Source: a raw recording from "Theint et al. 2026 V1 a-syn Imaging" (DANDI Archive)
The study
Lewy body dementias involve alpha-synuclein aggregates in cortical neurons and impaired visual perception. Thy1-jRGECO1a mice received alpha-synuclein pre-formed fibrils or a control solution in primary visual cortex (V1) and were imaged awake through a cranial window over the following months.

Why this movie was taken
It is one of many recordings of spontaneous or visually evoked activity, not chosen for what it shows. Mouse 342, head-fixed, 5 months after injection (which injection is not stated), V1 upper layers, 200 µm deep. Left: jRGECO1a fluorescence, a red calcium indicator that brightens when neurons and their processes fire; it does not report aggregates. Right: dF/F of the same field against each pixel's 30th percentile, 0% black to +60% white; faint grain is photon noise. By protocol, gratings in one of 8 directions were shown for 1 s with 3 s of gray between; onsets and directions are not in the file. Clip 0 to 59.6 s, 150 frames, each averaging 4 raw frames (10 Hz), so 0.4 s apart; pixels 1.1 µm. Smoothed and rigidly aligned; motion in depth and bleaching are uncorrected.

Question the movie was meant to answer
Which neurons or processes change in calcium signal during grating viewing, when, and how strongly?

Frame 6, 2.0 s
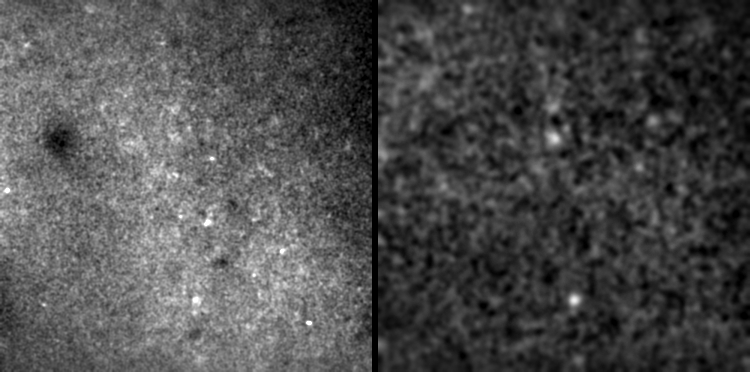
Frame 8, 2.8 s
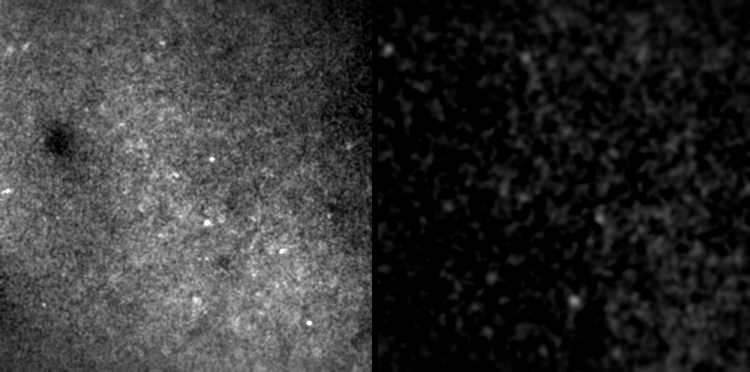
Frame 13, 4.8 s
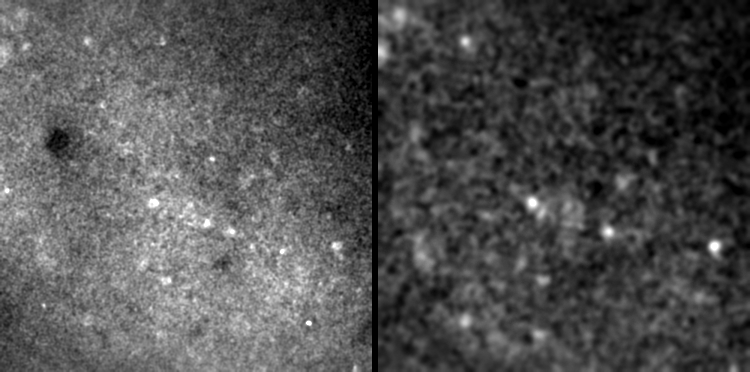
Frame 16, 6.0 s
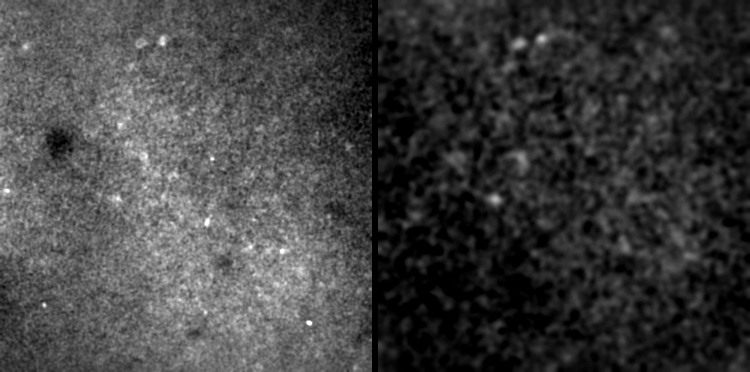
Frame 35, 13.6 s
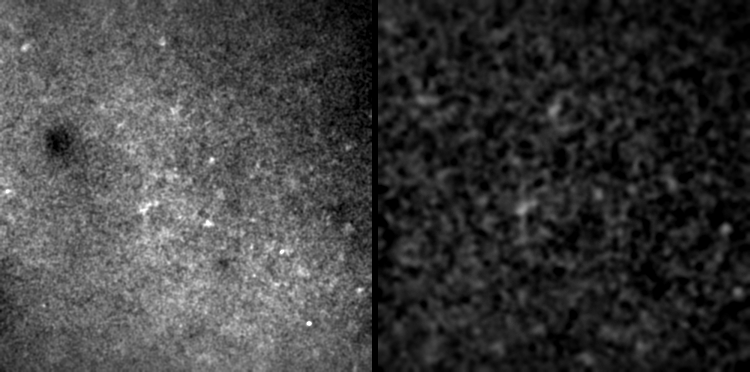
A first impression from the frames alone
The same cells or processes light up again about 32 s later, as a fixed order of eight gratings would produce. Seen: the upper-central site of 1.6-2.0 s and the lower-central site of 2.0-2.8 s both recur at 34.0 s. The lower-central site just below is weakly up at 10.0 s and strong at 42.0 s. The upper-left cell that stands out at 22.0 s stands out again at 54.4 s. Both of those epochs have neuropil biased to the upper left, then a field-wide trough. An upper-central site faintly visible in the 22.8 s trough is strong at 54.4-55.2 s. Inference: eight directions at 4 s each take 32 s, so a fixed order would bring the same stimulus back at this lag. This could give direction-matched responses even without a stimulus log, which the notes treated as impossible. Against it: I chose the matches after the fact. Some of these sites also fire elsewhere (the lower-central pair at 20.4 and 56.0 s, the upper-central site at 45.6 s). The 34.0 s lower-central profile is elongated and may merge two neighbours. The notes found no matching cells at 46.0 s (for 14.0 s) or 58.0 s (for 26.0 s), and the right-edge cell's bouts do not repeat.

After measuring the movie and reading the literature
Some V1 sites refire every 32 seconds
In one recording of a mouse watching moving stripes, a minority of spots in visual cortex tend to light up again 32 seconds later, as expected if the eight stripe directions were shown in one repeating order, although the stimulus record needed to prove this is missing.

Do the same bright sites in mouse V1 return after 32 s because eight grating directions, 4 s apart, came in a repeating order? The decisive tests, a stimulus log or the paper's Methods, are unavailable, and the clip holds under two cycles. What follows is therefore inference from recurrence.

The reader's examples are real but mixed: four of six named sites show a clear pair 32-32.4 s apart. The reader merged two neighbours, one site's first event is too faint, and most sites also fire at unmatched times. The reader also missed a good pair, 13.6-14.0 and 45.6-46.0 s.

To avoid choosing by eye, I detected 190 sites automatically and removed local neuropil and each site's mean trial. All seven pairs of trials eight apart resemble each other more than the mean of other pairs, with a peak at exactly 32.0 s. Among all 5,040 ways of pairing early with late trials, this pairing is the best (p=0.0002 at one trial phase, median 0.003), even without the named sites. The other lags tested are flat, and motion, focus and field brightness do not explain it. A minority of sites carries it: 29 of 190 pass individually, against 9.5 expected by chance.

The effect is small. Strong events refire on the matched trial in 18 of 137 cases, against 73 of 822 on other late trials, and a lag of four trials gives the same rate, 29 of 222. Four trials could mean the same orientation moving the other way, but the pattern test shows nothing there.

Three other grating movies, each from another mouse, lean the same way (z about 2.1-2.2), but two of them weaken under other processing, none peaks at exactly 32.0 s, and the event count goes the other way in mouse 967. Two spontaneous movies of the same mouse are negative, and there the test does detect implanted repeats in 5-10% of sites. They passed through the same alignment, averaging and baseline, so processing is an unlikely cause.

The best explanation is ordinary: direction-tuned neurons answer when their direction returns (about 85% for this recording, 70% for the other grating movies). Recurrence is seen; direction as its cause is untested, and the sequence was not recovered. Tuned repeatable responses in Thy1-jRGECO1a V1 are known (PMC6181368). What is left is practical: recordings archived without a log might be grouped into matched trials, once the authors confirm the order.

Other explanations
1. Hand-picked coincidence under random order: about 6%. For: small effect, weak replicates. Against: best of 5,040 pairings, z 3.0 without the named sites (23), 29 of 190 sites v 9.5 expected (30).
2. General trial locking at every multiple of 4 s: real, but mean trial removed and lags 4-7, 9, 10 are flat in the pattern test (27). Partly supported by the 4-trial refire tie (30).
3. Motion, focus or light leak: <3%. Shift and focus autocorrelation at 32 s is 0.06, 0.03, -0.10; effect survives regression (27). Bright-minus-dim change is proportional to brightness (15-18%), not constant (16). Tested in the main movie only.
4. Intrinsic rhythm near 32 s: about 3%. Absent in 2 of 2 spontaneous movies with a positive control (30), but those are shallower and a month earlier.
5. Block-randomised order that happened to repeat or nearly repeat in this clip: about 4%; higher for the other movies.
6. Learned sequence position, not direction: not separable under a fixed order.
Processing: alignment, 4-frame averaging (10 frames per 4 s trial), smoothing and one baseline per pixel contain no 32 s step, and the identically processed spontaneous movies are negative. The 60 s excerpt limits the evidence to one repeat.

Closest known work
Nearest: PMC6181368 (passages opened). Thy1-jRGECO1a mice, V1 layer 2/3, 8 grating directions, tuned single-trial responses over 5 repeats. Same: indicator, area, repeatable tuned responses. Differs: anesthetized, stimulus times known. Left as new: only that matched trials in this archive can be inferred from recurrence without a log.
PMC6448874 (passages opened): V1, 8 directions, five repeats, pseudo-random order unique to each experiment. Differs: opposite order design, known log.
PMC8643497 (passage opened): seeded alpha-synuclein, cortical two-photon imaging; nothing on gratings in the passage returned; its shuffle null uses circular shifts.
PMC8397766, PMC4040453 (abstract openings only, not opened; 14, 21): reliability of V1 responses to known repeated stimuli.
One search on recovering stimulus order without a log found nothing close (21); that is too little to claim it has not been done.

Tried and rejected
- Circular-shift null suggested by the first reader (11): rejected, since each shifted trace keeps its own autocorrelation and the null itself peaks at 32 s. Against even this null the main movie's top lag is 32.0 s (z 4.4), but other movies peak elsewhere (18, 20, 30 s).
- Free trial permutation (13, 17, 20): main movie lag 8 p 0.013 unfiltered with lag 1 similar at p 0.015 (13), 0.002 filtered (17). Biased towards middle lags by filtering, so replaced by the exact matched-pairing test (23, 27, 30), which was chosen after these results.
- Field-mean autocorrelation highest at 32 s in the main movie (0.43; 8) but p 0.066 and not replicated (17).
- Folding at raw time modulo 4 s: no common onset phase (20).
- Circular-offset search for direction order: nothing beyond offset 0 (23).
- First motion check failed on a library argument (23); rerun in 27.

